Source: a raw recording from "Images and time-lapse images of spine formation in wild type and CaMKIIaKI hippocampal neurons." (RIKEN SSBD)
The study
The authors ask how CaMKIIα kinase activity and the small GTPase Rap1 regulate dendritic spines of mouse hippocampal neurons.

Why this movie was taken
It is one of six Rap1 movies, three with the CaMKII inhibitor KN93 and three with its inactive analogue KN92, made to compare the two treatments. This is a KN92 control. It shows dendrites and spines in a dissociated culture (16-21 days in vitro, 37 °C) expressing the FRET sensor Raichu-Rap1, by confocal time-lapse. KN92 (probably 10 µM) was added 30 min before imaging; no stimulus during the movie is recorded. Colour is the background-subtracted YFP/CFP ratio in steps, inferred as dark blue (low Rap1 activity), light blue, cyan, green, yellow, orange, red, magenta, white (high); the numeric range is unknown. Black lies outside a CFP threshold mask, so thin or dim processes can seem to break or vanish, and edge ratios are noisy. Nine frames, 30 min apart (0 to 4 h, no printed clock); 0.0932 µm per pixel, field about 48 µm wide. Any z projection or alignment is unrecorded.

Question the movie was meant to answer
How do Rap1 sensor ratio and spine shape behave over hours in dendrites given the inactive analogue?

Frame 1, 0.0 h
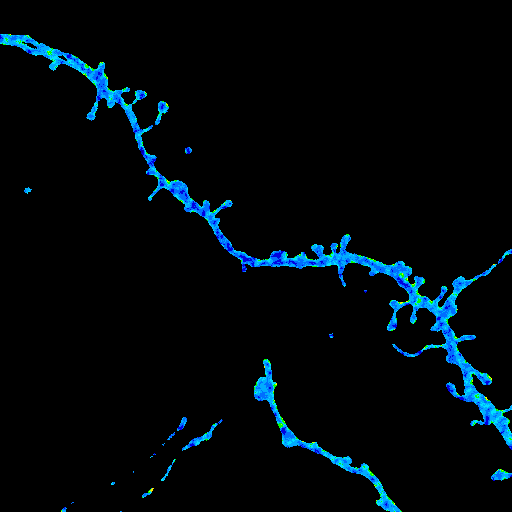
These hippocampal dendrites carry spines, actin-filled protrusions that typically receive excitatory synapses. In neurons generally, synaptic calcium entry activates CaMKIIα, which acts on actin and on regulators of small GTPases. Rap1 is switched on by exchange factors such as Epac2 and off by GAPs such as SynGAP, a CaMKII substrate; in other neuronal cultures, active Rap1 favours thinner spines. Raichu-Rap1 reports this balance, its YFP/CFP ratio rising as Rap1 activation gains over inactivation. KN92 should leave CaMKII working, so this movie gives the baseline against which KN93 is judged.

At the start, the main dendrite holds a mixed population: headed spines on distinct necks, stubby bumps, and slender filopodium-like processes, one a curved thread about 6 µm long. This suggests a network still making and remodelling contacts, though one frame cannot show turnover. Rap1 activity reads low and fairly even, with spine heads close to the shaft, so no spine stands out as a Rap1 hotspot; the scattered higher values lie mostly at noisy edges. A neighbouring neurite bears a large swelling with a short projection, whose identity is uncertain. Isolated pieces are probably parts of processes too dim for the mask, and one long-necked spine is probably continuous despite its gap.

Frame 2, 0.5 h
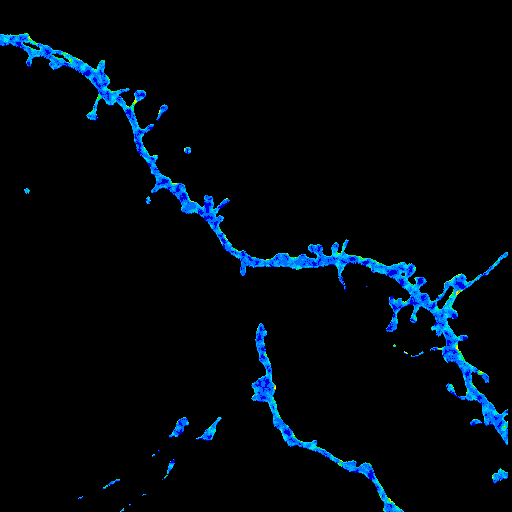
The dendrites are remodelling under KN92 while keeping most of their protrusions. The largest change is in the neighbouring neurite: its short projection has extended by about 3.5 µm, while the swelling behind it stays in place. Actin assembly, perhaps with microtubules following, probably drives this, so it looks more like neurite outgrowth than spine growth, although a process moving into focus could add apparent length.

On the main dendrite, most spines keep their positions, but their heads and lengths change in different directions. A long-necked spine on the upper dendrite has a smaller head and, far from it, a headed spine on the horizontal stretch is now slender. A finger-like spine on the descending shaft has shortened by almost 1 µm, while a stub below the upper bulge has lengthened slightly. Such opposing changes suggest local actin turnover rather than a dendrite-wide signal. The long curved thread now appears in pieces along its old path, so it has probably thinned or dimmed rather than retracted.

Rap1 activity reads slightly lower in shaft and spines together, and even the extending neurite tip shows no Rap1 hotspot. One interval cannot separate this small fall from drift.

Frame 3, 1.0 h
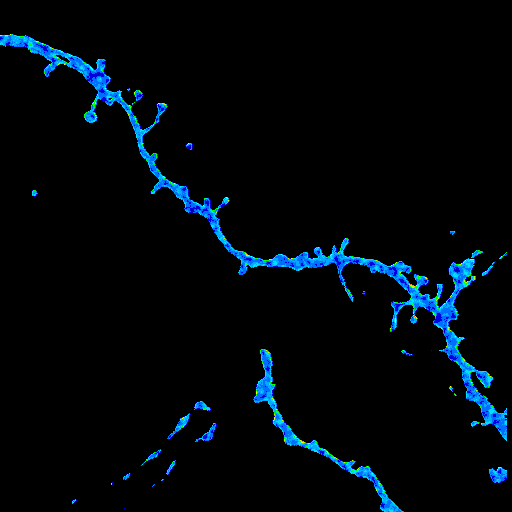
The neighbouring neurite's outgrowth has reversed. Its tip has pulled back about 2.4 µm, giving up most of the earlier gain, and the remaining projection is blunter while the swelling stays in place. This favours exploratory extension and retraction, probably with actin disassembly or contraction outpacing assembly, over sustained outgrowth, although a focus shift could contribute.

On the main dendrite, protrusions again change independently. The slender process below the horizontal stretch has lengthened by about 1.2 µm, while a nearby two-lobed spine now shows a small round head. One spine near the upper bend has a rounder head, and another farther along the right-hand descent has a broader one. Near the right-hand branch, a loop has opened into a separate short process and an enlarged head. A long spine neck is now continuous, whereas a neighbouring neck has broken in the mask, so such gaps need not mean spine loss.

Rap1 activity in the neighbouring neurite recovers about half of its earlier dip, but the main dendrite's shaft stays at its lowered level, so the two processes have not returned together to their starting state. Neither the growing nor the retracting process shows a clear Rap1 hotspot.

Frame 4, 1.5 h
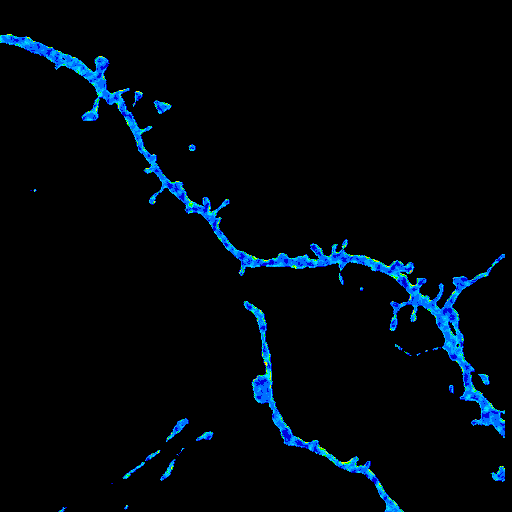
The neighbouring neurite has resumed outgrowth: its tip advances about 5 µm, passing its 0.5 h reach, while the swelling stays behind as a rounder bulge beside a now slender shaft. Extension, retraction and a larger extension in successive intervals fit an exploring tip with net gain so far. Actin-driven protrusion, probably consolidated by microtubules, could produce this, though a process rising into focus could add length.

On the main dendrite, the slender process below the horizontal stretch loses about 1.8 µm, more than its earlier gain, as expected of an exploratory filopodium. Meanwhile, a stubby spine near the upper bend has gained a rounded head, and a forked process farther right has a fuller tip. A protrusion on the upper shaft is reduced to a nub, through retraction or loss of focus. The curved thread reappears along its old path, supporting persistence.

Rap1 activity remains low and even, without a clear hotspot at the advancing tip or the enlarging head, so these shape changes occur without a resolvable local Rap1 change.

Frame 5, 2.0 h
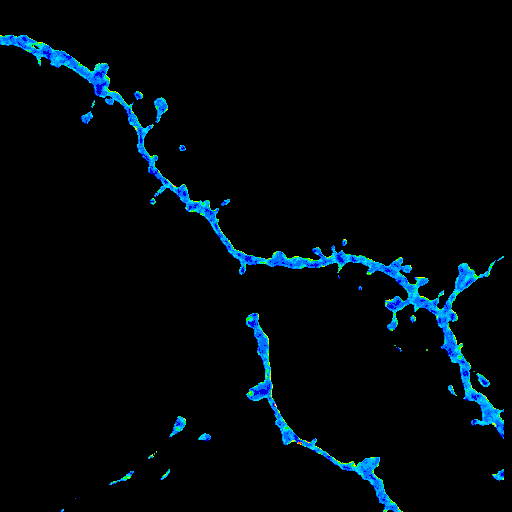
The neighbouring neurite has stopped advancing and is redistributing its volume. Its tip has pulled back by roughly 1.5 µm, keeping most of the last gain, and has become blunter over a thicker stretch of shaft. The swelling, rounded before, now projects sideways as a lobe, and farther back two small stubs have given way to a broad enlargement beside thinned shaft. Cytoplasm or organelles are probably moving between these sites while actin reshapes the membrane, though a focus shift could contribute.

On the main dendrite, heads enlarge as slender processes shrink. The forked process gains a full head at its branch point, and the right-hand branch carries a larger one, while the curved process between them is reduced to a short stub. The long thread is down to traces; because several necks also break in the mask, dimming may explain part of this.

Rap1 activity reads slightly higher along much of the main dendrite, most clearly on its right-hand part, without picking out the enlarged heads. Many edges also read high while the mask is at its smallest so far, so a dimmer image could explain much of this rise. Small higher patches at the neurite tip and lobe end need to recur before they count as local activation.

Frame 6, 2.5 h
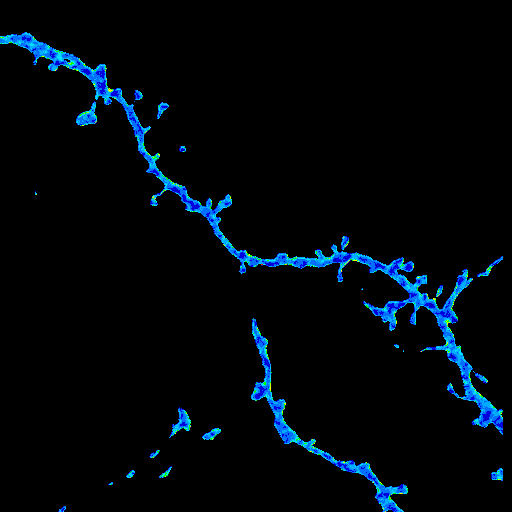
The trend at 2.0 h toward larger heads and shrinking slender processes does not hold, so it was local fluctuation rather than coordinated maturation. On the main dendrite, the forked process sends a pointed extension about 2 µm beyond its head. The base of the long curved thread reappears, now joined to the descending shaft for about 2.4 µm along its old path, so the thread was probably dim at 2.0 h rather than lost. The right-hand branch's broad head has given way to slender prongs. On the upper dendrite, one headed spine shrinks while another swells, consistent with spine-by-spine actin turnover; several necks rejoin the mask, supporting persistence.

The neighbouring neurite's blunt tip has tapered and its lobe has shrunk. A new bulge appears just behind the lobe. Farther back the broad enlargement has flattened and, beyond it toward the older shaft, a round-ended side projection about 2 µm long has appeared, consistent with continued volume redistribution.

Rap1 activity reads slightly lower overall, including in the new protrusions. The higher patches at the neurite tip and lobe end did not persist, so they were probably noise or transient.

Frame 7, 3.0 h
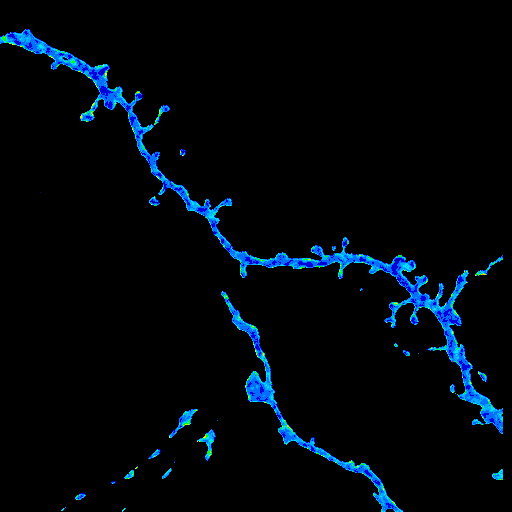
The neighbouring neurite is growing again along a new course: its tip advances about 4 µm and bends away from its previous line. Its side lobe has more than regained its lost size, while the bulge just behind it has gone and the shaft there has thinned. Probably cytoplasm or organelles moved forward into the lobe as actin and microtubules extended the tip, though focus may contribute. Farther back, the round-ended side projection has disappeared and only a small stub stands on the opposite side of the shaft, so the projection lasted no more than about an hour, unless it left focus.

On the main dendrite, the forked process loses its pointed extension and its bulky head thins, marking that extension as transient. Nearby spines change the other way: a stub on the horizontal stretch and a slender process beside the fork gain rounded heads. On the upper dendrite, the largest head shrinks, while two long-necked spines rejoin the shaft, supporting their persistence.

Rap1 activity stays low. Sparse higher readings at the neurite tip and spine edges form no sustained hotspot, so neither growth nor head enlargement requires a Rap1 rise resolvable here.

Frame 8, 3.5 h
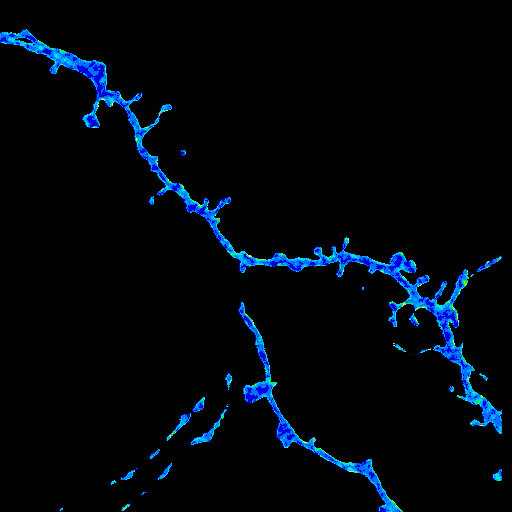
The neighbouring neurite has withdrawn its newest segment: its tip pulls back about 2 µm and the remaining shaft straightens, so the bend at 3.0 h was exploratory rather than committed steering. Tension along the shaft, probably from actomyosin contraction as tip adhesions released, could explain both changes, although focus may contribute. Meanwhile, the side lobe loses its forward-pointing part and the enlargement behind it swells, suggesting that some volume moved back toward the older shaft. Two dim processes nearby show more of their length, through growth or brightening past the mask.

On the main dendrite, the upper enlargement broadens and the spine below it gains a bulkier head, while one just beyond it becomes slender and the separate head before the bend shrinks. A speck on the horizontal stretch joins the shaft as a slender spine, and the long thread partly reappears, supporting persistence.

Rap1 activity reads a little lower again, most clearly inside the neurite's side lobe and the upper enlargement. The retracting tip and the swelling spine head show no rise, and scattered higher edge pixels do not mark either change.

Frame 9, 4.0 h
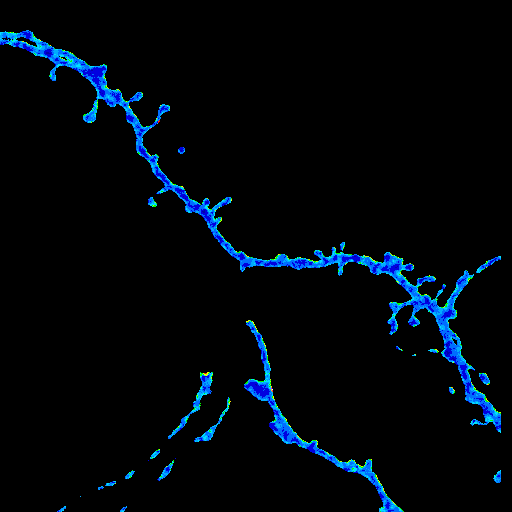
The neighbouring neurite keeps retracting: its tip pulls back nearly another 2 µm, yet its reach stays well beyond the 0 h projection, so four hours of stop-and-go exploration leave net outgrowth. Its side lobe narrows to a point while the enlargement behind spreads along the shaft toward it, again suggesting shifting volume. Nearby, the dim fragments join into one process with a wider end, through growth or refocusing.

On the main dendrite, the bulky head below the upper enlargement shrinks to a small round one, so its 3.5 h gain was transient. The two-lobed spine just before the fork becomes a broad bulge plus a small round head, and the next spine along stretches into a hooked process. The detached stub beside the fork rejoins its shaft as a headed spine, supporting persistence.

Rap1 activity remains low and stays below its starting level throughout shaft and neurite; nearly half of that fall came in the first 30 min. Bleaching or drift could produce such a shared decline. High readings at two process ends are confined to edges. This control therefore shows continual local remodelling, probably actin-driven, on a low and slowly falling Rap1 reading; what KN93 changes needs its own movies.

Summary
Dendritic spines are actin-filled compartments whose shape follows local actin turnover. In neurons generally, calcium and CaMKIIα influence this turnover partly through small GTPases. Raichu-Rap1 reports the balance between Rap1 exchange factors and GAPs, and KN92 should leave CaMKII active. From 0 to 4 h, the main dendrite kept its course and many protrusion sites while individual heads and processes changed independently. A slender process lengthened at 1.0 h and shortened by 1.5 h. The forked process had a full head at 2.0 h, a pointed extension at 2.5 h and a thin head at 3.0 h. The right-hand branch lost its broad head after 2.0 h. A neighbouring neurite advanced in bouts (0.5, 1.5, 3.0 h) and pulled back between them (1.0, 2.0, 3.5 to 4.0 h), reaching about 8 µm beyond its start at 3.0 h and ending about 4 µm beyond it. Rap1 activity stayed low without a sustained hotspot, but its reading fell gradually in dendrite and neurite alike.

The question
The movie answers partly. With KN92, Rap1 activity stays low and similar in spines and shaft. Its reading inside the processes falls by about 0.7 of a colour step over 4 h, nearly half of it in the first 30 min, with a small partial rise at 2.0 h. Bleaching or drift could cause this, and it is not a constant KN92 effect: of two other KN92 recordings, the reading climbs in one and changes little in the other. Spine shape fluctuates in opposing directions while many sites persist (1.0, 2.0, 3.0 and 4.0 h), and long necks and the base of the curved thread rejoin the mask after gaps. No head enlargement or retraction coincides with a clear local Rap1 change. Thirty-minute sampling could miss brief signals, and masking and focus limit measurements of spine size and loss. One control cell cannot show what KN93 does.

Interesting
1. The neighbouring neurite grows past a swelling that stays in place (0 to 4 h). The swelling may be a former growth cone or an organelle store that supplies the tip. The advance is fairly certain, the store a guess. Tubulin and mitochondrial markers in z-stacks, with axonal and dendritic staining afterwards, would test it.

2. Spine sites outlast their heads: the fork and long-necked spines persist while their heads swell and shrink. A synaptic or adhesive anchor may hold the site while actin turns over. Confidence is moderate, because focus alters apparent size. Imaging PSD-95, actin and a volume marker together every minute would test it.

3. Shaft bulges also come and go: a large one on the upper dendrite at 0 h is smaller by 1.0 h and nearly flat by 3.0 h. Passing mitochondria or endosomes, or local swelling, could explain this. Confidence is low to moderate; organelle labels with volumetric imaging would separate these.

